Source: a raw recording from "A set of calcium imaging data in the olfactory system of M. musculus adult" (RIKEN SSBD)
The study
The authors use in vivo two-photon GCaMP imaging of sensory neuron cell bodies, their axon terminals in glomeruli, and mitral/tufted cells, to compare activity during nasal airflow and during odors at several dilutions.

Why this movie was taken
It is one trial of a series on olfactory bulb glomeruli in a living mouse; the signal is inferred to come from mitral/tufted cell dendrites. The stimulus is an increase in nasal airflow (rates unknown); a companion trial uses amyl acetate. Artificial sniffing runs at one cycle per 0.6 s (inferred). Stimulus times are not recorded; onset at about 43 s is inferred from other sampled trials, and the end is unknown. Both panels show the same 493 x 24 µm strip, 0.66 µm per pixel. Top: GCaMP fluorescence (variant not recorded), gray, fixed contrast, lightly smoothed. Bottom: dF/F against the mean of 36-41 s, blurred: black no change, red +30%, yellow +80%, white +150% or more, blue -25%, cyan -50%. Frames are 0.105 s apart, each the mean of 3 scans, covering 36.0-63.8 s of a 70 s recording. There is no motion or bleaching correction, so drift, focus shifts or bleaching can also change the colors. The trial was not chosen for its content and may be uneventful.

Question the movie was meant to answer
Does glomerular calcium fluorescence change when nasal airflow is increased, and if so when, where and in which direction?

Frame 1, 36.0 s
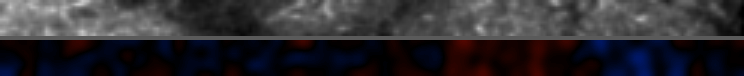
The olfactory bulb here is at rest, before the inferred airflow step, and its glomeruli show only modest ongoing calcium fluctuations. In each glomerulus, axons of sensory neurons sharing one odorant receptor release glutamate onto the apical tufts of mitral and tufted cells, while local periglomerular and short-axon cells shape that input, largely by inhibition. GCaMP, inferred to lie in the mitral/tufted dendrites, reports their calcium, which rises with synaptic drive and spiking. The strip crosses several patches of mottled neuropil, probably separate glomeruli with interwoven dendritic branches, parted by a dimmer gap that probably contains fewer labelled dendrites.

Artificial sniffing already moves air across the epithelium every 0.6 s. In other work, many mouse sensory neurons respond to mechanical pressure as well as odor, so stronger airflow could excite some glomeruli, while lateral inhibition or lower tonic drive could quiet others. The experiment tests this without adding odor.

At this moment one neuropil patch sits slightly above its 36-41 s mean and its neighbor slightly below, with little deviation elsewhere. This could be glomerulus-specific spontaneous or sniff-locked activity, but one frame cannot exclude noise or a small focus shift. The frame also belongs to its own baseline, so neither difference is a response to the stimulus.

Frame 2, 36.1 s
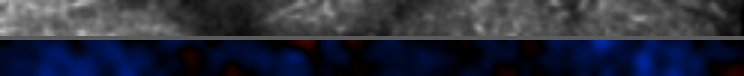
The bulb is still in its resting state, and the glomeruli show no lasting change in activity. Within about 0.1 s, the neuropil patch that sat above its mean falls to slightly below it. Both end glomeruli dip by about 3-5% at the same time, so the decline spans most of the strip.

Glomeruli fed by different receptor types could fall together if the 0.6 s artificial sniff cycle paces their input, with calcium being cleared from the mitral/tufted dendrites between inhalations. The drop exceeds the 1-2% noise expected for a whole glomerulus, and it is small enough for GCaMP, which usually decays over a few hundred milliseconds. A small axial movement of the brain would fit as well. The neuropil texture stays in register, which argues against a large sideways shift but does not rule out a focus change.

The raised patch fell along with the others, so its brief elevation may only mean that it runs slightly later in a shared cycle. The airflow step is still about 7 s away, so this is a sample of background variability.

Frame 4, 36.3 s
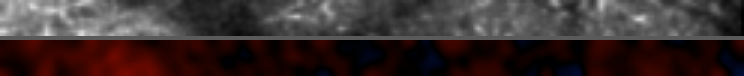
The glomeruli swing from slightly below their resting mean to slightly above it within about 0.2 s, still well before the inferred airflow step. The rise passes through a mixed state. It ends strongest in the bright neuropil at one end of the strip, about 7% above the mean overall and 12% in places, and is weaker and patchy in the other glomeruli.

One possible cause is the artificial sniff: an inhalation could make sensory axons release glutamate, letting calcium into the mitral/tufted tufts. GCaMP rises faster than it decays, so this timing is plausible, and the unequal size could mean that receptor types differ in their sensitivity to airflow. This makes sniff pacing somewhat more credible than in my last note, but one swing is not a rhythm. Small axial brain movement could also raise several glomeruli together, unequally. A repeat about 0.6 s later would favor sniff pacing, though breathing or pulse could also move the tissue rhythmically.

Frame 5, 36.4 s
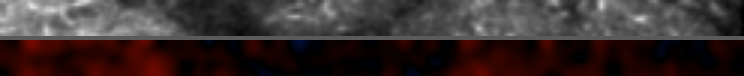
The glomeruli stay slightly above their resting mean, so the small rise in the last note outlasts a single frame, though it is not growing into a clear response. The bright neuropil at one end of the strip holds at about +6%, although part of the area that had been highest eases by about 5%. The broad glomerulus is still gaining, from about +1% to +4%, while the far end slips from about +4% to +2%.

If an artificial sniff drove the rise, lingering dendritic calcium and slow GCaMP decay would keep fluorescence up for a few frames, as the broad elevation does. The late gain in the broad glomerulus could mean that its receptor input arrives later in the sniff. The local easing in the bright neuropil is small enough to be noise or a slight focus change, and the texture stays nearly in register sideways. Sniff pacing remains possible but untested, because less than one 0.6 s cycle has passed.

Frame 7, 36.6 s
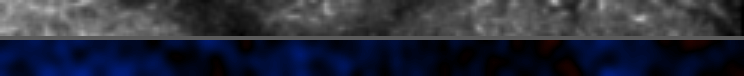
The glomeruli swing from slightly above their resting mean to slightly below it within about 0.2 s, still well before the inferred airflow step. The bright neuropil and its neighbor fall first, while a glomerulus farther along stays raised for about 0.1 s longer, then settles near baseline.

This second shallow trough comes roughly 0.5 s after the first, close to the 0.6 s artificial sniff given the coarse sampling. Sensory input may therefore pause between inhalations, letting mitral/tufted dendrites clear calcium, and the lag could mean that glomeruli follow the sniff at different phases.

The drop is fast for GCaMP decay, however. It also reaches the dim gap, and fine dendritic detail in the bright neuropil softens, so rhythmic focus movement from breathing explains it at least as well. The elevation I read as lingering calcium in the last note was brief, which weakens that reading.

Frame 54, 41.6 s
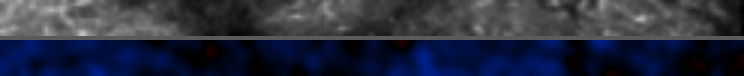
The glomeruli are in the same resting state as five seconds ago, still before the inferred airflow step. Calcium averaged over each sniff has stayed within about 1-2% of its mean, so there is no sign of substantial bleaching or of a lasting change in the mitral/tufted dendrites.

The swing has recurred throughout, with a period of 0.60 s that matches the artificial sniff and rules out simple noise. The bright end swings by about 6-9% either side of its mean and the other glomeruli by less. In the last cycle the bright neuropil and the glomerulus at the far end rise first, while the one between them only climbs back to its mean 0.1-0.2 s later. Different receptor inputs, or local inhibition, could produce such phase differences, and they are harder to explain by a uniform focus shift.

Movement is not excluded, because the fall takes only 0.2-0.3 s and tissue tilt could make different glomeruli brighten at different times, although sideways displacement stays below about 0.1 µm. Any airflow response should exceed this resting cycle of roughly ±10%.

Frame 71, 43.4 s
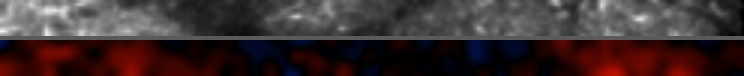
The end glomeruli may be starting to respond to the airflow step, because their latest sniff-period upswing is steeper and larger than before. For most of the interval the resting cycle continued: both end glomeruli rose first, to about 3-5% above their mean, the broad glomerulus between them followed about 0.1 s later, and all returned to a shallow trough after about 0.6 s. From that trough, the bright end then climbs within about 0.1 s to +7% and the far end to +10%, reaching 13-16% in places, whereas at the same phase one cycle earlier they were only 1-2% above their mean.

If airflow has increased near the inferred 43 s, stronger mechanical drive to sensory neurons could release more glutamate per inhalation onto mitral/tufted tufts. The broad glomerulus stays near baseline, but it normally lags, so this does not yet show insensitivity or inhibition.

The repeated lag supports glomerulus-specific sniff timing, without excluding tissue tilt. The far end already exceeds its largest resting peak of about 6%, but one frame is not proof; a response should enlarge following cycles too.

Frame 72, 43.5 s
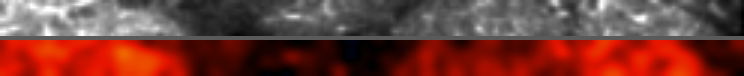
The glomeruli are now responding beyond their resting sniff cycle, most likely to the stronger airflow. Within about 0.1 s the mitral/tufted dendrites in both end glomeruli climb to roughly 30% above their mean, and near 40% in places, whereas their resting peaks stayed below 10%. The broad glomerulus, near baseline a moment ago, follows with a patchy rise of about 15%, which keeps its usual lag and weakens the idea that it is insensitive or inhibited.

The smaller neuropil patch beside the dim gap stays near baseline apart from one weak spot. Such uneven recruitment fits receptor-specific mechanical sensitivity, with more glutamate released per inhalation onto some tufts than others, although local inhibition could also hold a patch down. Residual odor carried by the faster air could also contribute.

The dendritic texture brightens in place, so sideways drift is unlikely. A focus jump caused by the airflow change remains possible; a response that builds or persists over the next sniffs would argue against a brief jump.

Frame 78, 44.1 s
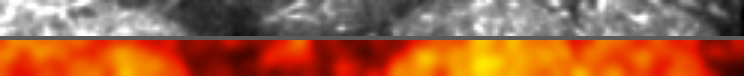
The glomeruli are now clearly responding, with calcium building across two sniff cycles, most likely because stronger airflow drives more sensory input. Mitral/tufted dendrites in both end glomeruli peak near +35-40% at about 43.6 s, fall to roughly +20% by 43.9 s, then climb again to about +45%. Their trough stays above baseline, so the sniff rhythm now rides on raised calcium.

The broad glomerulus starts later but barely dips, holding about +50% while its neighbors fall, then reaching about +60%, and nearly +70% in its core. The same indicator decays visibly next door, so slow GCaMP alone does not explain this plateau; its inputs or dendrites probably stay active longer between inhalations.

The small patch beside the dim gap is late rather than unresponsive: it clears its resting range from about 43.7-43.8 s and reaches about +23%, or nearly +40% along one dendrite, perhaps through a higher threshold or slower release from inhibition. These separate time courses, with texture in register, make a single focus jump unlikely.

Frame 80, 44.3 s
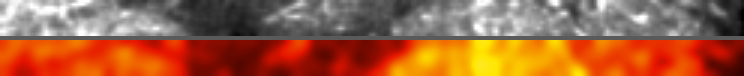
The glomeruli are separating in time within the second enlarged sniff: calcium is held in the broad glomerulus while it begins to clear from the others. Mitral/tufted tufts in the broad glomerulus gain most in the first 0.1 s, then hold at about +65%, and near +75% in the core. Over the same 0.2 s, the bright end glomerulus slips to about +40%, the far end eases only slightly, and the small patch fades a little to about +20%, with its brightest dendrite near +30%.

The step in signal between the broad glomerulus and its far-end neighbor widens from about 12 to 20 percentage points across what is probably their shared border. Tufts this close parting company fit separate receptor inputs better than a focus shift or light spreading from one glomerulus. The sustained peak probably reflects later or longer sensory drive, with each sniff adding to calcium left from the last, though slower local inhibition could also delay it.

The dim gap is raised too, by about 15-18%, and detector offset makes percentage changes look smaller in such dim tissue. Its gain may be scattered or out-of-focus light from the neuropil, so most of the added light, but not all of it, is glomerular.

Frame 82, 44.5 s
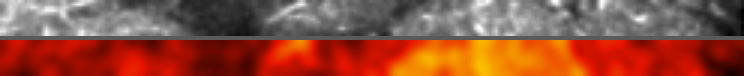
The glomeruli are entering the falling phase of the second enlarged sniff, except for the small patch beside the dim gap, which is rising out of step. Mitral/tufted dendrites in the bright end glomerulus drop from about +40% to +20% within 0.2 s, close to their level in the previous trough, so calcium there may no longer be building from sniff to sniff. The far-end glomerulus eases toward +30%. The broad glomerulus finally declines too, but only to about +55-70%, consistent with its longer-lasting drive.

The small patch climbs to roughly +30%, and nearer +50% along a dendrite that stays sharp and in place. Its earlier fade was therefore brief. This second rise comes about 0.5-0.6 s after its first, so it may follow the sniff at nearly the opposite phase to the bright end, through late sensory input or rebound from inhibition. Opposite changes weaken a shared brightness artifact, although tissue tilt could still contribute.

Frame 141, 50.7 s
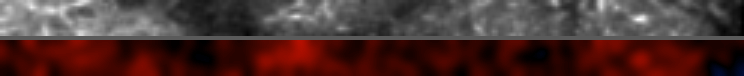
By 50.7 s the glomeruli have largely recovered from the airflow response. Averaged over each sniff, mitral/tufted calcium in the broad glomerulus falls gradually from about +60% at 44.3 s to half of that by 46.2 s and +7% by 50 s. Both end glomeruli follow a similar course, with the sniff rhythm riding on the decline, while the small patch loses half its gain only near 48 s. In the latest cycles the broad glomerulus peaks near +12% and returns almost to baseline by 50.5 s, so its plateau between inhalations is gone. The bright end swings from about +11% to -4% and back within 0.6 s.

A decline spread over several sniffs fits adaptation. In other work, glomeruli habituated to 30 s of odor mainly through the sensory neurons (PMC4585128), while repeated odor could weaken bulb output although its input held steady (PMC8474650). A return to lower airflow is less likely: in a companion odor trial of the same field one glomerulus is still raised by about 25% at this time, so if the two share a schedule the stimulus is still on. No glomerulus stays below baseline, so there is no sign of lasting suppression or substantial bleaching.

The small patch peaks near +14% around 50.6 s, ahead of the bright end at about 50.8 s. Since about 47 s it has tended to lead the bright end by roughly 0.1 s, whereas at rest the two rose together, so its timing has advanced rather than reversed.

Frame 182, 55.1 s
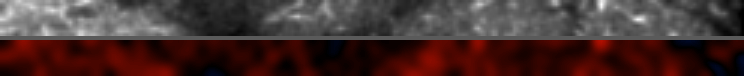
The glomeruli have settled into a sniff rhythm of resting size, with little left of the airflow response. From 51 s to 55 s mitral/tufted calcium averaged over each sniff stays only about 2-9% above the pre-stimulus mean. In the bright end the latest cycle runs from about +10% to -4% and back in roughly 0.6 s, much like the resting swing. The broad glomerulus now dips to about -3%, so calcium clears fully between inhalations. It is still low at about 54.8 s while both end glomeruli recover, keeping the lag of slightly under 0.1 s that it had before the stimulus.

A near-resting signal need not mean that airflow has returned to its lower rate. In a companion odor trial of the same field one glomerulus remains about 15% above baseline at this time, so the stimulus is probably still present and adaptation is the likelier reason that drive looks normal. The slightly raised level argues against substantial bleaching or focus loss.

The small patch stays slightly raised, at about +2 to +5%, through its neighbors' trough. Across the interval it still tends to peak roughly 0.1 s before the bright end, unlike at rest, which also suggests that its drive has not fully returned to the earlier state.

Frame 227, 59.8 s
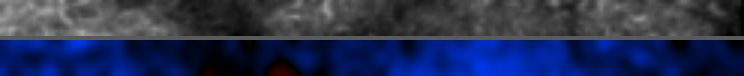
The glomeruli have dropped abruptly into a low-calcium state, most likely because the stronger airflow ended and left less excitatory drive than before the stimulus. From about 55.6 s mitral/tufted calcium in the broad glomerulus and both ends falls together, passing halfway at about 56.0 s and nearly complete by 56.6 s. Averaged over the sniff it settles near -18% in the broad glomerulus, -14% in the bright end and -10% in the far end. The small patch dips with them, rebounds briefly to about +3%, then falls some 0.7 s later to about -10%, and it no longer leads the bright end. The bright end's sniff swing halves to about 7% peak to peak, the broad glomerulus keeps even less, and neither reaches baseline.

In a companion odor trial of the same field the glomeruli also start to fall at about this time, which points to a common stimulus end. Adapted sensory neurons would then release less glutamate at the old airflow; prolonged local inhibition could also contribute. The broad glomerulus sinks only about 9% in the odor trial, where it had responded weakly, so the loss follows its own earlier response.

That pattern, the speed and the uneven depth argue against bleaching or a shared focus shift as the whole cause. Dendrites dim in place with a drift of only about 0.1 µm, but their fine contrast also weakens, so a small focus change remains possible.

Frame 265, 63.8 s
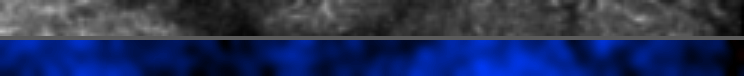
The glomeruli remain in the low-calcium state four seconds on, recovering only slightly, but the sniff still drives them. In the bright end, mitral/tufted calcium rises from about -15% to -4% by 63.4 s, then sinks back to -15% by 63.7 s. The broad glomerulus stays between about -17 and -13%, and across the interval it still trails the bright end by just under 0.1 s. Sniff averages have crept up from about -14 to -9% in the bright end and from -17 to -15% in the broad glomerulus.

Sensory input therefore probably still arrives with each inhalation, on a lower calcium floor. The bright end's swing is about two-thirds of its resting size and the broad glomerulus's about half, so the rhythm is only partly restored. The deepest loss is in the broad glomerulus, which had the largest response; this fits adapted sensory neurons, depressed glutamate release or lingering inhibition there after airflow returned to its lower rate. The dim gap dips by about 5%, but it also rose with its neighbors, so it probably carries some of their light and is weak evidence for bleaching or focus drift.

Overall, the inferred airflow step produced a staggered rise, adaptation over several seconds and then an abrupt undershoot whose recovery is still incomplete.

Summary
In each glomerulus, sensory axons sharing one receptor drive mitral/tufted dendrites, and local interneurons curb that drive. GCaMP, inferred to be in the dendrites, reports their calcium.

From 36 to 43 s the glomeruli cycled by less than about ±10% with a 0.60 s period, matching the sniff, and the broad glomerulus trailed the end glomeruli by 0.07-0.1 s. From 43.4 s calcium rose: both end glomeruli first, then the broad glomerulus about 0.1 s later, then the small patch by the dim gap from about 43.7 s. The ends peaked near +45%, the small patch near +29%, and the broad glomerulus near +65%, or +75% in its core. Averaged over sniffs, the broad and end glomeruli lost half their gain by 46.0-46.4 s and the small patch by about 48 s.

A sniff rhythm of near-resting size on a slightly raised level continued until about 55.5 s. Calcium then fell within about 1 s, settling near -18% in the broad glomerulus, -14% in the bright end and -10% elsewhere, and had recovered only slightly by 63.8 s. The earlier decay was therefore probably adaptation under continued airflow.

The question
Yes for fluorescence; the cause is inferred. Glomerular calcium rises from 43.4 s in the ends, 43.5 s in the broad glomerulus and about 43.7 s in the small patch, most strongly in the broad one; frames 43.5-44.5 s show this best. It decays over several seconds. A decrease below baseline follows from about 55.6 s, deepest in the broad glomerulus.

The companion odor trial of the same field, used for comparison, gives a different glomerular pattern: the far end responds most and the broad glomerulus only weakly. Its fall below baseline also begins near 55.6-55.8 s, suggesting a shared stimulus end. Staggered timing, sideways drift of only about 0.1 µm and undershoots that differ between trials in step with the responses argue against focus or bleaching as the whole explanation. Stimulus times remain inferred and this is one airflow trial, so airflow as the cause is likely rather than shown. The signal also cannot separate mechanical drive from residual odor; in anesthetized rats, deodorized airflow alone altered the firing of 27% of mitral/tufted cells (PMC3027679).

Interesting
1. The fall near 56 s takes about 1 s, unlike the earlier decay over several seconds. It probably marks airflow returning to its lower rate, with adapted sensory input or lingering inhibition leaving calcium below baseline. I am fairly sure of the stimulus end, less of the mechanism; fine dendritic contrast also weakens, so a small focus change may add. Logging airflow, varying step duration and imaging a calcium-insensitive marker would test it.

2. The broad glomerulus trails its neighbors by just under 0.1 s before, during and after the response, and holds a plateau between early enlarged sniffs. Its receptor input may be later or longer, or its inhibition weaker; in other work, inhalation-linked timing varies already among sensory inputs and more among mitral/tufted cells (PMC6597857). I am fairly sure of the timing, less of the cause. Imaging axon terminals and mitral/tufted tufts together, at faster rates and several sniff periods, would separate these.

3. The small patch responds late, decays slowly and shifts its sniff timing: it rises with the bright end at rest, leads it by about 0.1 s during most of the response until about 55 s, and rejoins it afterward. The far end shows a comparable advance in the odor trial, so a change in drive could be advancing the phase, perhaps with inhibition. I have moderate confidence, because the patch's rhythm is weak. Sniff-triggered averages over many trials, with and without GABA receptor block, would test it.

